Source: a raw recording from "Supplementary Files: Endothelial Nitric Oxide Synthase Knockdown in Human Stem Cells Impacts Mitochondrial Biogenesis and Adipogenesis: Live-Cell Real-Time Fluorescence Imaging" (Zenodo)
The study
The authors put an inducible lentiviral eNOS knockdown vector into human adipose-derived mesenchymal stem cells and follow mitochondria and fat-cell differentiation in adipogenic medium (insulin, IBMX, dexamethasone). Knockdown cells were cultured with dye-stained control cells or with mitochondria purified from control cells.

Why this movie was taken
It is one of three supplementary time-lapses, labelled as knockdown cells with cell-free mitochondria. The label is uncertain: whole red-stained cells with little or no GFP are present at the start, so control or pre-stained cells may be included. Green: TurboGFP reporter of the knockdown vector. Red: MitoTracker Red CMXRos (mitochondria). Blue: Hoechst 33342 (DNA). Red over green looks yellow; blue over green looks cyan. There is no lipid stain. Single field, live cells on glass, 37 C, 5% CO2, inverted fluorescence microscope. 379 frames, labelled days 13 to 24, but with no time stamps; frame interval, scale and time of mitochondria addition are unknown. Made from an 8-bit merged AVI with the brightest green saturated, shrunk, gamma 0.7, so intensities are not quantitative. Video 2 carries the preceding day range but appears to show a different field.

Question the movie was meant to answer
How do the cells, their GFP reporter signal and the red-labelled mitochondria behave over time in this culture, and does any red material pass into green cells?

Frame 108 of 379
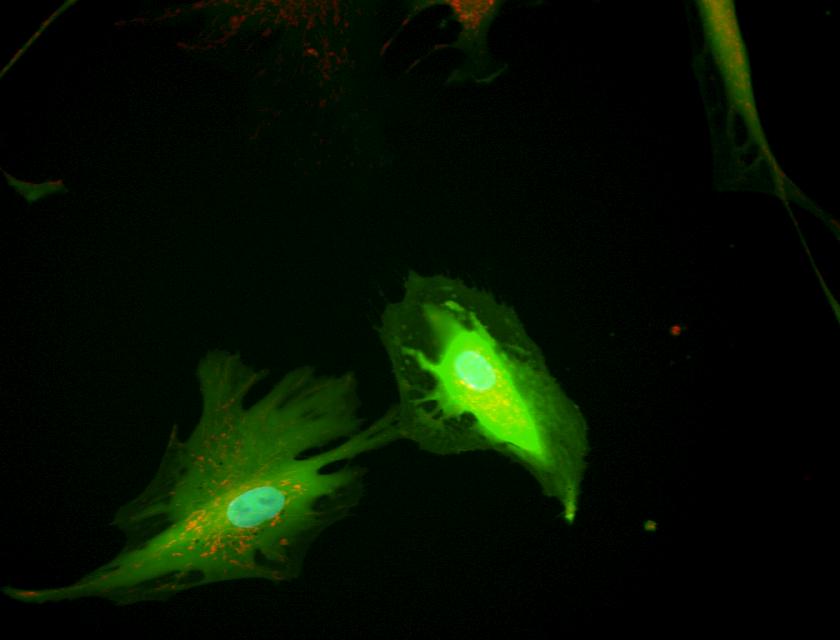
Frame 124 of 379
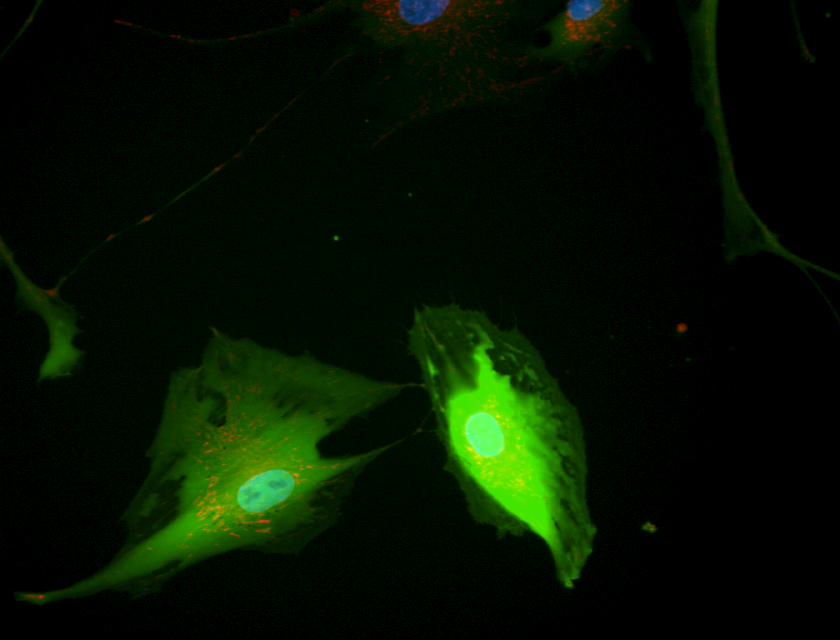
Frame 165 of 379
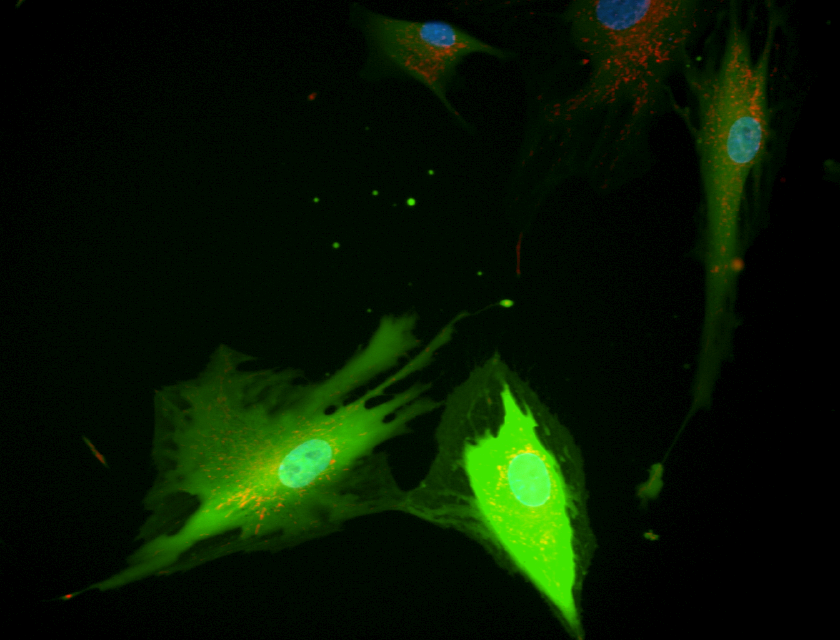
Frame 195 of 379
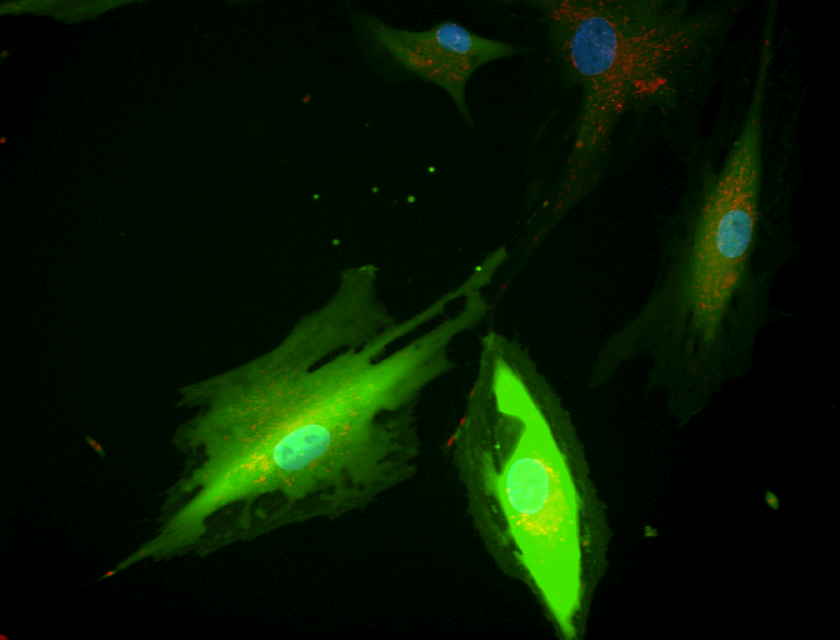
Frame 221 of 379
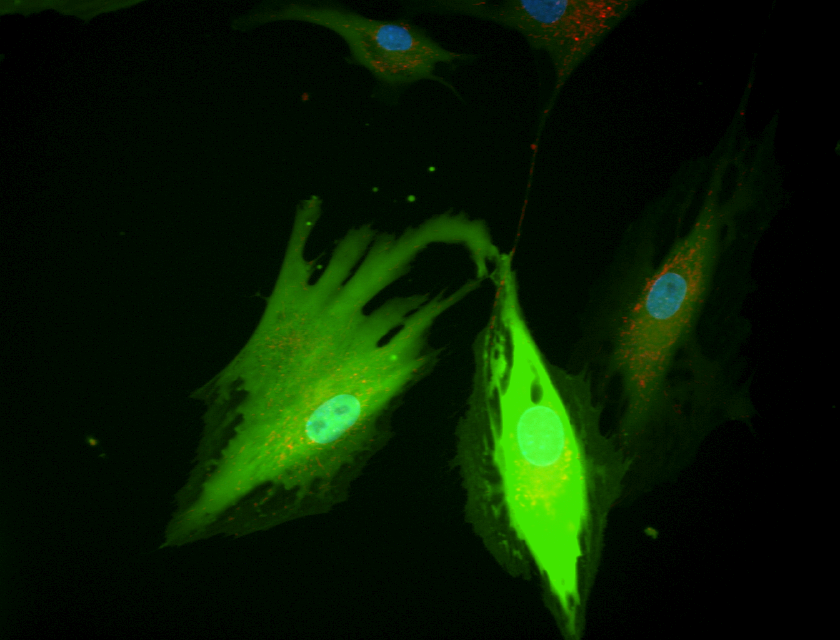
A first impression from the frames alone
A cell returns to its own shed mitochondria-labelled particle, reels it in and apparently takes it up. Seen: the particle waits on the glass, becomes linked to the process by a fine filament, is drawn in, travels toward the cell body, enters a TurboGFP-poor pocket that tightens, and then moves with the cell. Established: particles bound to filopodia or retraction fibres can be carried inward by actin retrograde flow (PMC2518865). Inference: the cell recycles its own material, which would look like mitochondrial transfer in an endpoint image. Internalisation lacks depth evidence.

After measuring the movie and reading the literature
Cell retrieves dropped red particle, perhaps engulfing it
In one event, a stem cell left a red-stained speck on the glass, came back much later, drew it in along a thin thread and surrounded it with a closing hollow that looks like engulfment, but entry into the cell and the origin of the speck were not tested.

Three tests this claim needs cannot be run here: depth or membrane imaging for entry, donor-specific tags for origin, and inhibitors for mechanism. The one in-movie control went against the simple reading: of two particles in GFP-poor pockets, the pocket closed in one, and the other was left outside on the glass.

What is seen is one event. A round red body accompanies the right-hand stem cell from frame 1, slides to its edge by frame 18, and is left when the process it sits on retracts at about frames 63-70. It waits on the glass, wandering only about 3 px (SD), to about frame 142. The same cell sends a process back; a fine green thread joins the two at 142-145, and the body is drawn about 42 px sideways and then about 100 px up the process. Progress then reverses for a while. The body loses red even before contact (about 3,000-3,800 to 2,050-2,400) and later its visible green part, so only part of it may be followed.

At frame 183 the clump lies in a round, rimmed hole in the TurboGFP signal. The hole shrinks from 81 to 21 px by 186, rebounds at 187-189 and is gone by 196, while the red persists. The offset from the nucleus stays at 64-75 px over frames 184-201, but later varies from 48 to 88 px with weak contrast. Closure of a macropinosome or phagosome fits this best (inference, about 60%).

A flat widefield image could produce the pocket from a particle above or below the cell, and the second particle shows that this happens. Gamma, shrinking and 8-bit merging make intensities approximate, but would not create a rimmed hole that follows the particle. All frames were kept, and no repeated frames were found in 130-199. The weakest identity link is a 30-px jump at 182-183.

"Own" is not supported. The body is present and often out of focus in the first frames and moves over the cell like something carried; its green content does not settle its origin. Debris or an aggregate is more likely.

The nearest paper opened is PMC4190914, which shows engulfment of added mitochondria by mesenchymal cells. Human MSCs also phagocytose apoptotic fragments (PMC9537123), and particles move inward on filopodia (PMC2518865). The source paper claims red-dot uptake in general but does not describe this event in the passages read. What is left as new is the drop-and-retrieve sequence, seen once. Its use is as a caution: red in a green cell can come from picked-up debris, and a pocket in a flat image does not prove entry.

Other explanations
1. Surface or underside indentation without entry (about 35%). FOR: the second particle proves a GFP-poor pocket can hold an outside object; another body rides cells out of focus; no depth data. AGAINST: the focal pocket closes and the particle then moves with the cell, though riding on the upper surface is not excluded.
2. Foreign or dead-cell debris, or an aggregate of added material, carried and dropped rather than shed by this cell (about 65-70%; compatible with engulfment). FOR: present in frame 1, often out of focus, moves over the cell independently; slightly greener than the cell's mitochondria (G/R 0.06-0.07 against 0.033-0.048). AGAINST: the 99th percentile of mitochondrial pixels reaches G/R 0.13-0.17, so the green difference is not decisive; ageing debris may autofluoresce.
3. Migrasome or retraction-fibre product (about 10%). FOR: left as the process retracts. AGAINST: the body existed before the retraction.
4. Different objects at 146 and 183 (about 10-15%). FOR: red and green loss, shape change, 30-px jump. AGAINST: a red clump is visible in nearly every frame and its old place is empty at 183.
5. Display, drift or repeated-frame artefact for the whole sequence (under 3%). Widefield overlap of an outside particle with the cell is rival 1, not this one.

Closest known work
NEAREST: PMC4190914 (opened, passages): isolated DsRed-mitochondria appear to be engulfed by human endometrial mesenchymal cells in time-lapse, with macropinocytosis implicated by inhibitors and dye leakage noted. Same: a mesenchymal cell actively takes in surface-attached red material. Left as new here: only that the body was earlier carried and dropped by the same cell, in one event.
PMC9537123 (opened, passages): about 91-94% of human MSCs phagocytosed apoptotic cell fragments; Muse cells broke large fragments into smaller ones. Differs: confocal, added heterologous fragments.
PMC2518865 (opened, first part): HPV-16 pseudovirions move inward on filopodia and retraction fibres by actin retrograde flow, with entry at the cell body. Differs: 55-nm virus.
PMC9023195 (opened, passages): migrasome review; vesicles left by cells are taken up by surrounding cells. Retrieval by the depositing cell is not mentioned in the passages read.
PMC7914526 (opened): source paper, general uptake claim.
Not opened, search openings only: PMC5634993 (macropinocytic entry of isolated mitochondria), PMC10917768 and PMC13030966 (MitoTracker limits as a transfer marker), PMC6427835 (filopodia extend, engulf and retract with myelin debris).

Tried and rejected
The first automatic tracks (wrong seed; a check after frame 147, lost the particle; a check after frame 18, drifted onto the cell) were discarded. Tracking was redone with hand-set anchors and local refinement, so identity through 147-192 depends partly on visual linking, and the link in frames 18-63 is visual only. Motion after 201 rests on hand anchors and weak contrast, and the nucleus distance there varies from 48 to 88 px. The green-content test of origin was inconclusive. GFP exclusion alone was rejected as proof of uptake because of the second particle. No scale or time interval, so no speeds.

